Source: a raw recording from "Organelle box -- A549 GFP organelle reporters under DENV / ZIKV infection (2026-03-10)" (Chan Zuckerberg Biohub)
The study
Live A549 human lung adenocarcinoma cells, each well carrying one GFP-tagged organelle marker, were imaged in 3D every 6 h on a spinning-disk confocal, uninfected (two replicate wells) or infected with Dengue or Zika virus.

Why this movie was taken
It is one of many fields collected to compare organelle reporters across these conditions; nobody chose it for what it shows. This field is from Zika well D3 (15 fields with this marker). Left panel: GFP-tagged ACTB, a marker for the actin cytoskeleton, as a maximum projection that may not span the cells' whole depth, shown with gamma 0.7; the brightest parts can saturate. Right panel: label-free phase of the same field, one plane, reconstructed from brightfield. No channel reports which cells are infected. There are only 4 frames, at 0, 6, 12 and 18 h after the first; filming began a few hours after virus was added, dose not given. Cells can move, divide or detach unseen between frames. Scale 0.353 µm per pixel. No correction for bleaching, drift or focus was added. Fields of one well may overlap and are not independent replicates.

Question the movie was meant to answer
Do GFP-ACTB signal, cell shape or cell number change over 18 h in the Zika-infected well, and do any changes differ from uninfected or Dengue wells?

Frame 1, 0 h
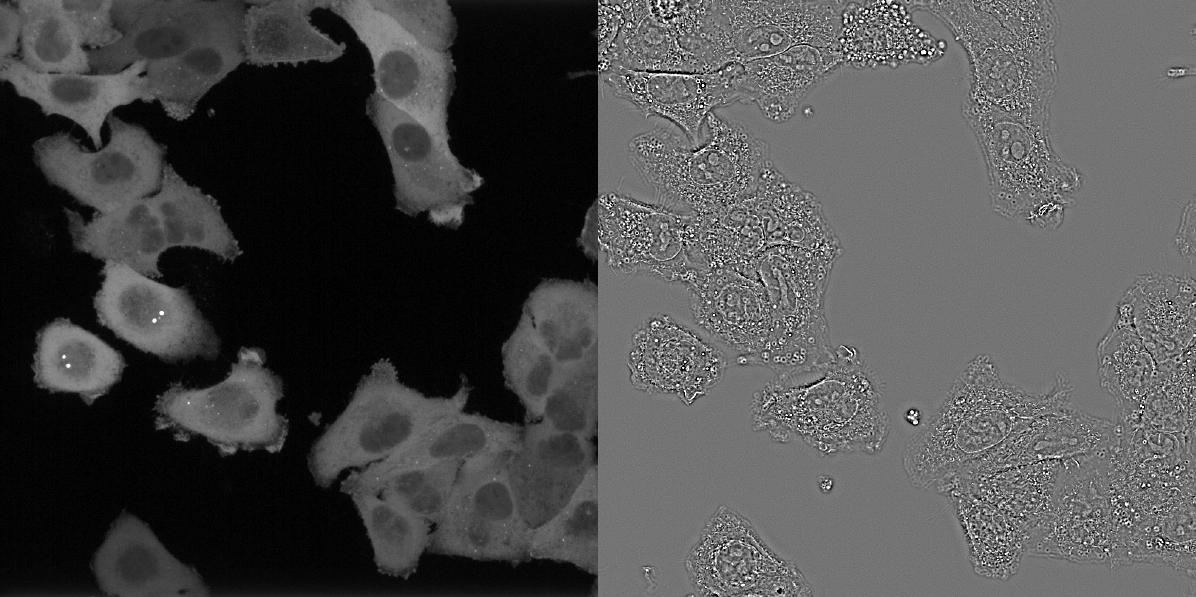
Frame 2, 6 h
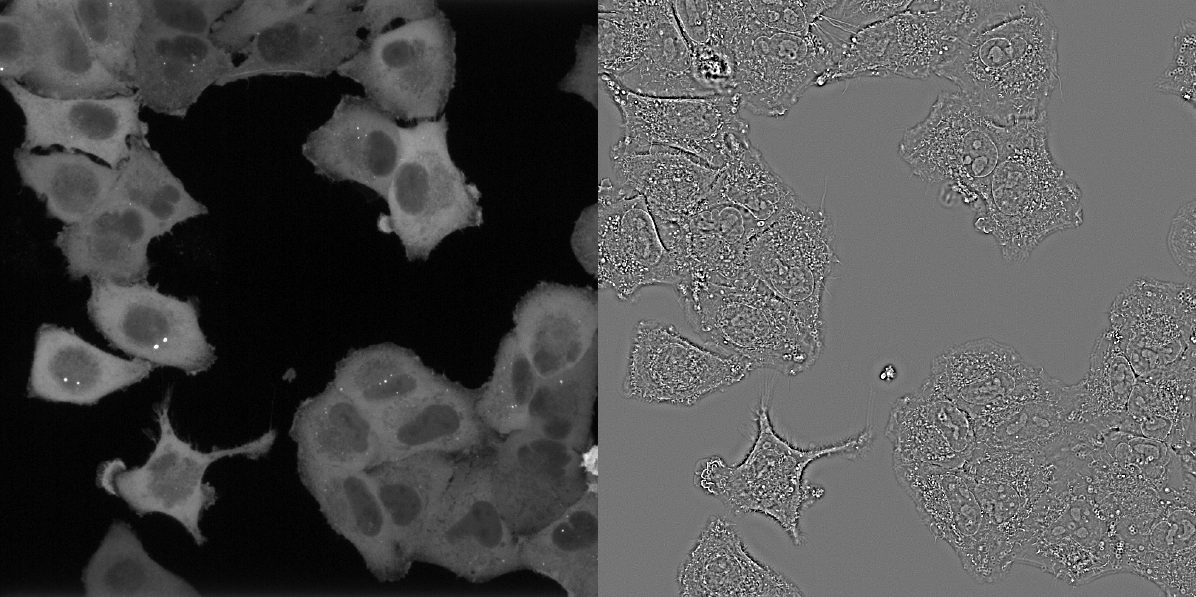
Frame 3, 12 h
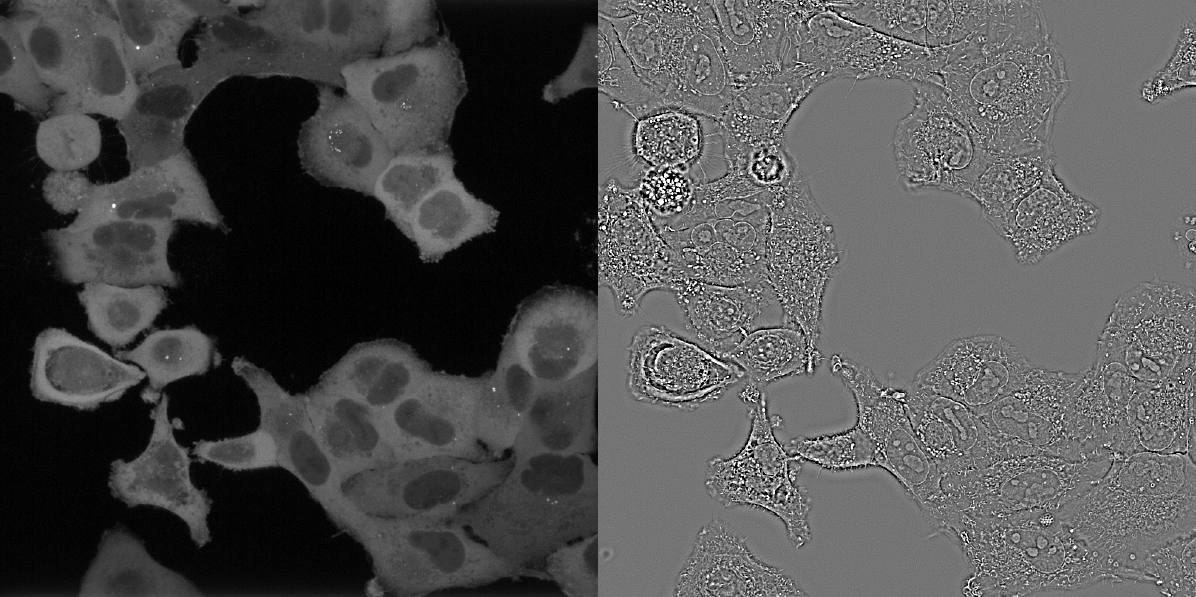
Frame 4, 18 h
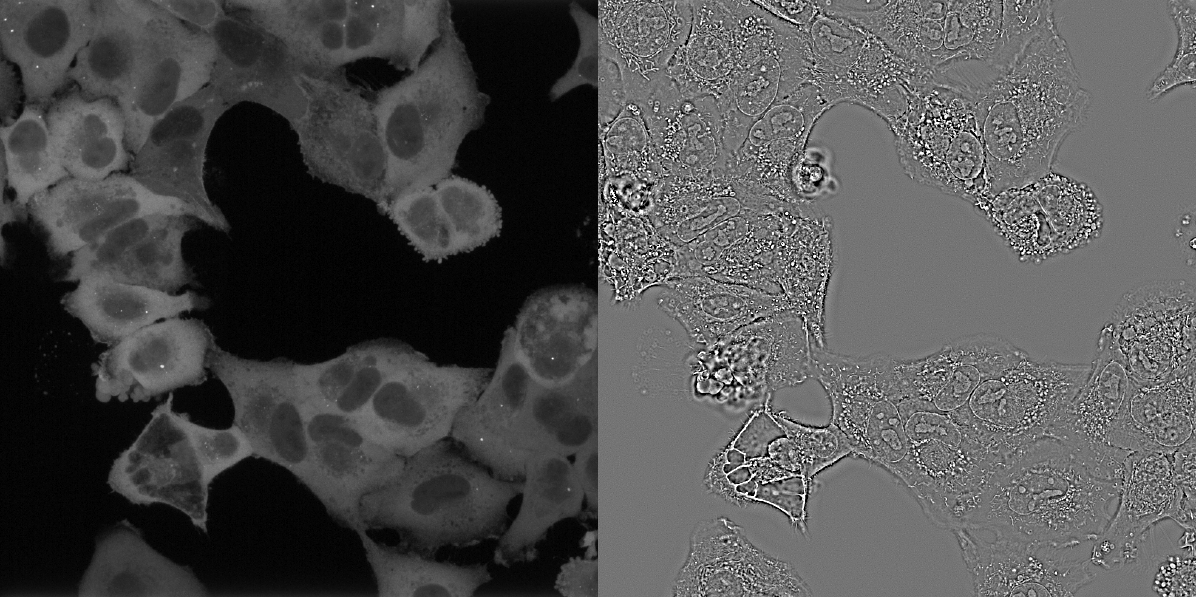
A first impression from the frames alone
One migratory cell becomes filled with large GFP-ACTB-poor compartments within 6 h but stays attached. Seen: the cell is patchy inside at 12 h. By 18 h large compartments, much dimmer than the rim, fill most of it and leave actin-containing cytoplasm in thin partitions. Its angular outline and attachment persist, and phase shows sharp partitions around smoother interiors. Known: Zika can cause ER-derived vacuolation in other cells. Inference: swelling of one membrane system without rounding or blebbing resembles a paraptosis-like or methuosis-like state more than apoptosis. The same cell ruffled strongly at 0 and 6 h, so macropinosomes are a real alternative to ER. Infection of this cell is not shown.

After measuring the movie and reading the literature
Zika-well lung cell swells with huge vacuoles
Between 12 and 18 hours of filming, one attached cell in a Zika-treated well filled with large compartments poor in GFP-actin; one cell in another field of that well changed in a similar way, but whether either cell was infected is unknown.

What is missing comes first: no test here shows infection, membrane origin, closure in 3D, or death. My automatic comparison across conditions failed, with many false hits in controls. What stands is a description.

A star-shaped A549 cell in the Zika well (1 of 1 named cell) is mottled at 12 h, with dim patches of 38-41 GFP units against 56-67 in cytoplasm. By 18 h it holds two large and about four small compartments with sharp phase outlines. Their GFP is 0.29 of the cell's cytoplasm, at hand-placed points, against 0.46-0.79 for nuclei in five cells of the frame. The GFP-poor share of the mask rises from 0-10% to 19-39%, depending on cut-off, so the compartments do not fill most of the cell. The mask includes part of a touching neighbour. Interiors are smoother than cytoplasm, though less so than empty background. The cell stays spread and attached.

The image is a maximum projection. It keeps the brightest layer, so it would hide vacuoles rather than invent dark ones; dimness therefore suggests compartments spanning much of the imaged depth. It could still mix in overlap with the neighbour, and may not span the whole cell. The single-plane phase image shows the same borders independently of the projection.

Among five other movies, one, from the same well, shows a similar cell. Three points of its perinuclear zone are 15-18 against 34 in the nucleus, but a fourth is 36, so the ring is incomplete. It already has small dim spots at 12 h. Its neighbour looks similar but measures only 0.76 of its rim and is not counted. A third Zika field has small pockets only. None of one Dengue and two uninfected fields shows a comparable cell by eye, although one Dengue cell has small phase holes. Two of three Zika fields against none of three others is weak (one-sided p = 0.2), and all Zika fields share one well.

ER dilation is the best guess, at about even odds, because Zika is known to cause ER-derived vacuoles and because of the partial perinuclear zone. Macropinosome swelling is a real alternative, since this cell ruffled at 0 and 6 h. Non-viral vacuolation is not excluded.

No paper accompanies the record. The nearest opened papers describe Zika vacuolation in myoblasts and neural progenitors, and a review summarises it; the original report could not be opened. What is left as new is one followed A549 cell, with one similar cell. Blind scoring of all 62 fields, then ER, dextran and viral stains, would decide it.

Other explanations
Macropinosome/endolysosome swelling (methuosis-like), about 25%. For: the same cell ruffles at 0 and 6 h; smooth compartments. Against: ruffled cells in the control fields did not vacuolate, by eye and not counted; the partial perinuclear zone in ZIKV_2 fits less well. Needs dextran and endosome markers.
Vacuolation unrelated to virus (well, stress, reporter or light), about 17%. For: one well, few cells, infection unknown; a DENV_1 cell has phase holes. Against: nothing comparable in three non-Zika fields, a small sample.
Folds, thinning or overlap with the neighbour, about 7%. For: the neighbour touches and partly overlaps the middle strip; no z-stack. Against: matching outlines in both channels.
Focus, display or saturation artefact, about 1%. Against: nearby structures in the frame look normal and two modalities agree.

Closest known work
Nearest opened: PMC7508361 (passages), Zika-infected human myoblasts with strong vacuolation and ER changes by EM at 48 h, caspase-independent, called paraptosis. Same: vacuolation under Zika. Differs: cell type, EM, infection known. PMC9555206 (passages): Zika-induced vacuoles in neural progenitors, by EM; no actin reporter.
PMC6971992 (review, passages): summarises time-lapse and EM evidence of ER-derived vacuoles leading to paraptosis-like death.
Primary source: Monel et al. 2017, PMC5470047, tried but not in the open collection; HeLa, fibroblasts and astrocytes according to a check.
PMC9431523 (passages): Zika cytopathic effect in A549 by impedance; the passages returned do not mention vacuoles. PMC13288479: Zika in A549, aggresomes; no match for vacuole, paraptosis or dilatation words.
PMC4329815 (abstract only): methuosis, the rival's known form.
Left as new: one A549 cell followed with an actin reporter, plus one similar cell.

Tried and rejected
Two automatic detectors of GFP-dim areas were meant to count vacuolated cells in all fields. They also picked up nuclei, gaps and dim cells beside bright ones, and gave many hits in Dengue and uninfected fields, so no automatic measurement separates the conditions. The comparison rests on eye. A through-hole reading is unlikely: GFP there is well above empty background, though blur could add some. A patchy cell at the right edge of the main field at 18 h has dim zones without sharp phase-bounded compartments and was not counted. My first version counted two ZIKV_2 cells as absent at 12 h; the measurements support one, with small precursors at 12 h.

